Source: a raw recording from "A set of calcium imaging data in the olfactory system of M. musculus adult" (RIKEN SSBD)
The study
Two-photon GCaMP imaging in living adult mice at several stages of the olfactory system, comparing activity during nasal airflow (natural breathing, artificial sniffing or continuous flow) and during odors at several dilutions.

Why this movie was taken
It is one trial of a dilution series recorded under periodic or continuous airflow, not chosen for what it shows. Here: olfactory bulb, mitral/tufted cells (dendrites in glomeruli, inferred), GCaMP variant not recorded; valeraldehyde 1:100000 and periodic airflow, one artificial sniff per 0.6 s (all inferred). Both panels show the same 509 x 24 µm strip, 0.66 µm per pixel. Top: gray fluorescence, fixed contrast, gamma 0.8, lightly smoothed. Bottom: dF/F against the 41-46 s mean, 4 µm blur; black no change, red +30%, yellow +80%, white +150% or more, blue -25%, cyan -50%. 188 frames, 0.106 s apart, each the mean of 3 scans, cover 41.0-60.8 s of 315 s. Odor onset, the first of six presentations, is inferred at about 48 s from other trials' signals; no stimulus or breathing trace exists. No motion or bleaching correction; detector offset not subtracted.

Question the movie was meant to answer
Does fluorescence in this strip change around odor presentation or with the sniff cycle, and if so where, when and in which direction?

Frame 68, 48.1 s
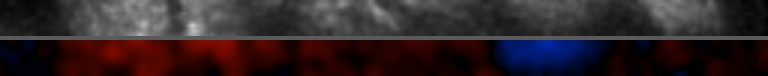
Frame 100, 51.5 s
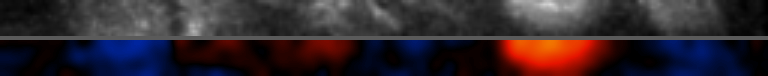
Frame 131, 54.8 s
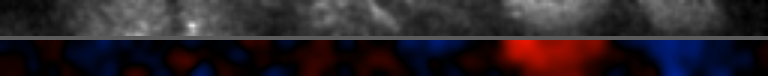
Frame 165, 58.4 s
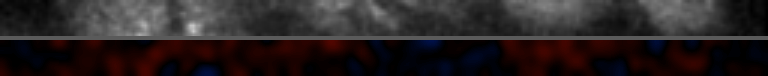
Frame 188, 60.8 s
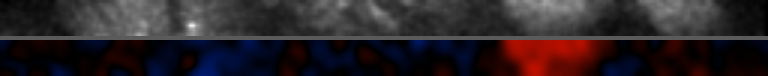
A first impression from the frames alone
One odor pulse gives three time courses: a plateau with a tail of several seconds in one glomerulus, a brief double peak in another, and a double peak then undershoot in a third. Seen: three glomeruli rise together at about 49.0 s. The neighbour holds above the top of the dF/F scale until about 50.0 s, and its tail lasts to about 58 s. At 49.5 s the first patch is only moderately raised between its two peaks, and it is below baseline by 50.5 s. Established: a shared odor time course and one indicator do not by themselves give opposite after-effects. Inference: the tail could be high-affinity receptors still driven by residual valeraldehyde, or prolonged glomerular excitation. A local difference in indicator level or saturation could also stretch the plateau, but would not produce an undershoot elsewhere.

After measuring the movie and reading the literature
One smell pulse, three different after-effects in neighbouring glomeruli
After the same brief smell, one input unit of a mouse's olfactory bulb stayed active for about ten seconds, a second fell back quickly, and a third fell below its starting level and followed the rhythm of airflow more weakly for about six seconds.

Not testable here: the other five presentations, the dilution series, sensory axons and the odor trace. The measurements below are seen; their causes are inferred from one presentation per condition.

The observation holds. Three of three responding glomeruli pass half-maximum in the same frame, about 49.1 s, then part company. The first patch gives two peaks 0.63 s apart (dF/F 1.56 and 1.36) and sinks to -17% averaged over three sniffs, against a pre-odor range of about ±2%. The edge glomerulus gives two peaks and a small dip. The neighbour of the last patch climbs to 2.3, its peaks nearly merged, then decays with a slow time constant near 5 s. Clipping affects part of it, but its unclipped half agrees. Movement is under one pixel.

The single comparison movie, with continuous airflow, separates the parts. Double peak, plateau and tail recur, so sniffing alone makes none of them; the odor probably came in about two pulses. The tail, in one of three glomeruli and two of two movies, lies below levels from which the first patch decays in half a second, which argues against saturation. Persisting odor and slow excitation both remain open.

The undershoot is clear in one of three glomeruli and nearly vanishes under continuous airflow. Its sniff-locked swing falls by about 30%, in 17 of 17 tiles of that patch, but in only 1 of 17 tiles of the neighbouring sniff-driven region, and recovers over about six seconds. The dip stays above that patch's continuous-flow level. A temporary loss of its airflow-driven activity fits best, at about even odds.

Three results count against widening this. The strongest odor responder keeps its weak sniff modulation. The edge glomerulus dips in both movies without strong sniff drive. In the first patch, swing and mean vary together (r = 0.98 after odor), so a nonlinear indicator could shrink the swing under plain inhibition. Continuous flow may also leave too little activity for inhibition to show. Sensory adaptation, lateral inhibition and after-hyperpolarization therefore all remain possible.

Scan averaging, gamma and display floor could not create changes lasting seconds in one patch; the excerpt could mislead only by showing the first presentation.

Diverse, prolonged and suppressive glomerular courses to one odor are established in PMC8059884, the nearest paper opened; responses outlasting sensory input appear in PMC6597857. What is left as new is narrow: one glomerulus whose airflow-locked swing weakens after odor. The probable source, Iwata et al. 2017 (cited), could not be opened and may plot these traces.

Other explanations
(1) Residual odor alone for N (45-50% as main cause). For: strongest response, slow decay. Neutral: the tail is not clearly more sniff-modulated than baseline and is as long under continuous flow; odor held in mucus predicts both. A dilution series is needed.
(2) Indicator saturation or level for N (about 10%). Against: the tail lies at 0.3-0.8, below P1's peaks, while P1 falls from 1.3 to 0 in about 0.5 s; unclipped N agrees. Unequal indicator level was not measured.
(3) Focus, motion, bleaching (under 5%). Shift 0.6 px or less, P2 flat, dip recovers.
(4) Lateral or feedback inhibition of P1 (about 25%). For: seconds-long recovery; a nonlinear indicator would also shrink the swing. Against: P2 untouched; P1 not suppressed under continuous flow while N stays active. But with little tonic activity there, inhibition may be invisible, so this control is weak.
(5) After-hyperpolarization in P1 output cells (about 20%). Against: P1's first peak was as large under continuous flow, with only -4% after; the same floor caveat applies.
(6) Airflow changed at the odor valve (about 5%). Against: P2's sniff amplitude is unchanged.

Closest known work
Nearest, opened: PMC8059884. Glutamate onto mitral/tufted dendrites shows fast-return, prolonged and suppressive or biphasic courses in different glomeruli for one odor, not due to indicator level; suppression is tied to reduced drive (OSN adaptation, receptor-level inhibition or ET cells). Same: diversity, slow return after offset, below-baseline signals. Left as new: the paired continuous-airflow comparison and the reduced sniff-locked swing, in one glomerulus.
PMC6597857 (opened): mitral/tufted responses vary in duration and can outlast sensory input.
PMC4585128 (opened): peripheral habituation for minutes after 30-s odor; different time scale, not the airflow response.
PMC7378796 (opened): sniff-locking in OSNs and M/T cells; no post-odor loss in the passages read.
PMC13116878 (opened): airflow drives glomerulus-specific basal activity; no short post-odor loss in the passages read.
PMC3610170 (opened): sniff-dependent M/T glomerular time courses.
Not opened: Patterson 2013, PMC3761593 (unavailable; odor afterimage by title) and Matsumoto 2009 (persistent mitral discharge; cited in PMC8059884).

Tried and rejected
Dropped: N plateau as display saturation (unclipped pixels agree). Dropped: double peak as sniff gating alone. Dropped: undershoot as one sniff phase (survives 3-sniff averaging, and all 6 phase bins are lower). Dropped: motion, bleaching.
Processing: each frame averages 3 scans (0.106 s against a 0.6 s sniff), which blurs peaks equally in all regions and cannot make changes lasting seconds. There is no depth projection. Black-level clipping did not make the P1 dip (P1 gray minimum 18), nor did the fit: starting at 50.7 s, straight or curved detrending gives 0.0463 and 0.0460. Detector offset changes percentages, not signs. The excerpt shows only the first of six presentations, so order or novelty effects and chance cannot be excluded.
Weakened: treating the smaller swing as separate proof of lost airflow drive. Not pursued: N's roughly opposite sniff phase. Drift in the last patch L is not clearly odor-linked (pre-odor minimum -0.097, post -0.140), so nothing is claimed. First registration failed, rerun in a check. Two calls were refused because the search limit was reached.

